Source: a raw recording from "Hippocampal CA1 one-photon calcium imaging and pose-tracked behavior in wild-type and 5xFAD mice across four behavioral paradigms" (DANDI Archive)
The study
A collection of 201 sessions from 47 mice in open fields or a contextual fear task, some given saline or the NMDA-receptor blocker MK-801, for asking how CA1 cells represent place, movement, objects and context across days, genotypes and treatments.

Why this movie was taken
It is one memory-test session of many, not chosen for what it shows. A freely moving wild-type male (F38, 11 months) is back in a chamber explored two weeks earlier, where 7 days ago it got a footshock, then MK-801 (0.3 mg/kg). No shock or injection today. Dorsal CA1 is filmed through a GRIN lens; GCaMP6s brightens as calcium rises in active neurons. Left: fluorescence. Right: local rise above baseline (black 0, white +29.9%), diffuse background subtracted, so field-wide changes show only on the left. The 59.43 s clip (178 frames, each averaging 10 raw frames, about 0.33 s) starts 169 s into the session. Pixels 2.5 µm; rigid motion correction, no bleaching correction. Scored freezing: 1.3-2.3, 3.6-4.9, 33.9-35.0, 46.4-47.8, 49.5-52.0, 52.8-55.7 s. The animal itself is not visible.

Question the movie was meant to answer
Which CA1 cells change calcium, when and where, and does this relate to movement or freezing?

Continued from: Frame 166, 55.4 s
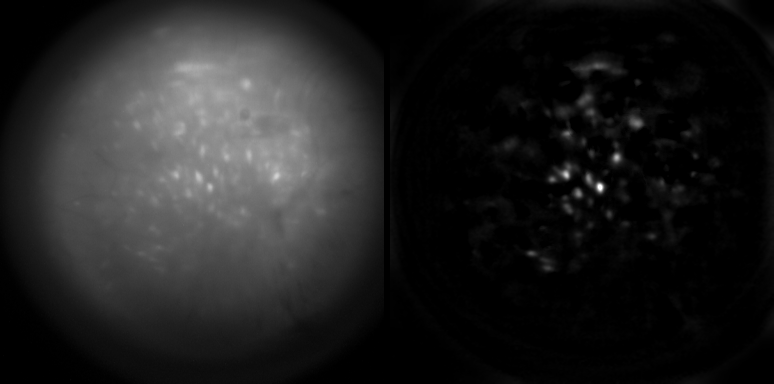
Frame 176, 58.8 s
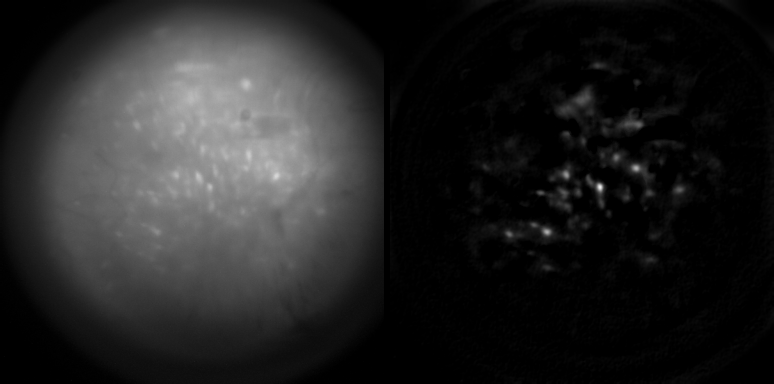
CA1 is recruiting a scattered new set of neurons after the freeze that ended at 55.7 s, while cells active during it continue to fade. Little changed in the first half second of renewed mobility. Small sources below the dimming row came up by 57.8 s, as did a cell toward the far edge. A soma on the sparse side appeared at 58.1 s and was bright by 58.4 s, and a neighbour joined it at 58.8 s, both visible in raw fluorescence. Another, beside the fading neuron above the pair, strengthened over the same period. These staggered onsets fit separate bursts, perhaps driven by resumed movement or a new position as body motion climbs from near zero, but their delay argues against a response locked to freeze offset.

The pair's compact soma has dropped to about +25%, roughly half its peak early in the previous freeze, with no new rise, so its firing has probably tapered off. A streak extending from it since about 58.1 s could be a calcium-filled neurite or an overlapping cell. The broad upper glow grew beside the artefactual dark block, so it is unreliable.

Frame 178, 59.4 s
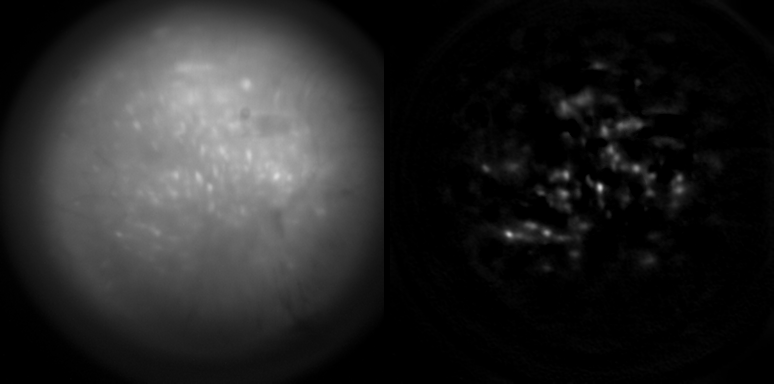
CA1 keeps recruiting scattered neurons after the last freeze, and activity on the sparse side passes to a neighbour. The soma that was bright at 58.8 s dims by 59.1 s, while the one that had just joined it becomes the brighter of the two and stays so at 59.4 s, with a third source between them also strengthening. These opposite changes fit separate bursts, one fading as the next begins. A streak linking these cells and running past them appeared within one frame; it could be a neurite, but stretched sources there and simultaneous rises across the field make a slight focus shift or motion blur a contributor as the mouse moves.

Above the pair, a string of small sources rises, while the cell that had strengthened by 58.8 s fades. Toward the far edge, a second source joins the active one. The pair's compact soma keeps slowly declining.

Over the clip, cells began firing in and out of freezing. New rises were fewer during freezing (about 3 against 5 per second across the field), but the bouts differed widely, from under 1 to about 9 per second, and no more single cells followed the bouts than chance predicts. Six short bouts without position cannot rule out place, movement or fear coding.

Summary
CA1 pyramidal cells fire sparsely because excitation from CA3 and entorhinal cortex competes with local inhibition. Spike bursts admit calcium, which GCaMP6s reports with a fast rise and slow fall; here most transients halve in about 4 s, so brightness outlasts firing. In this clip the active set kept turning over.

A lower-edge neuron dominated at 0.0 s, fired again at 3.4-4.4 s and faded from about 7 s, as a wide wave of cells came up at 8.4-10 s. An upper-middle cell rose by 16.1 s, kept gaining calcium until about 25 s and then declined. More neurons had joined by 19.5 s, a diagonal row lit up by 22.2 s, and sparse-side cells followed by 27.5 s. A curved chain formed at 31.2-31.6 s. Its middle soma fired repeatedly until about 50 s, joined by a touching neighbour at 41.6 s. New cells started during the 33.9 s freeze, and a compact set came up around 50.0 s, before activity waned through the last two freezes. Scattered neurons were recruited from 57.4 s to 59.4 s. Throughout, many visible somata showed little rise, as sparse coding predicts.

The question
The movie answers it partly. Which cells changed, where and when, is clear for bright, compact somata visible in raw fluorescence too (0.0, 19.5, 31.6, 43.0 s). It is unclear for the broad upper patches and the rod-like source, which change with the artefactual dark block.

No consistent link to freezing appears. New rises were rarer in freezing than outside it (about 3 against 5 per second), and a saline-treated mouse's clip gave a similar ratio, but the difference is borderline when freezing times are shifted along the clip. Bouts ranged from about 9 per second (33.9 s) to under 1 (52.8 s). Onsets rose only weakly with the body motion index, and much of the chain's recruitment came as motion fell. Place cannot be tested, because position is absent.

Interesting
1. Some neurons stayed active far longer than one burst. The chain's middle soma gained calcium again near 35, 39, 42 and 50 s, and the upper-middle cell climbed for about 10 s; plain decay explains neither. Other long fades need no further spiking, given the slow decay here. These cells could be interneurons, cells with sustained drive, or place cells while the mouse lingered. CA1 cells in slices can also fire persistently for seconds to tens of seconds after a brief input under a cholinergic agonist (PMC12714023). Renewed firing is fairly certain; cell type is unknown. Tracking-aligned traces plus interneuron labelling would test this.

2. Neighbours sometimes rose together within about half a second (31.2-31.6 s, 50.0 s), although two-photon imaging finds no local clustering of CA1 place fields (PMC12933062). Shared input is possible; scattered light or focus shift could mimic it. Confidence is low to moderate. Demixed traces, distance-correlation shuffles and two-photon imaging would test it.

3. Several neurons switched on during freezing: a scattered set at 34.2-34.9 s, one of which became among the strongest in the clip, and another cell at 50.7-51.7 s. Calcium left from movement cannot explain these. Ripple-related firing or memory recall is a guess. The onsets are fairly certain, their meaning is not. Freeze-aligned averages across the session, matched with ordinary pauses, and simultaneous ripple recording would test it.

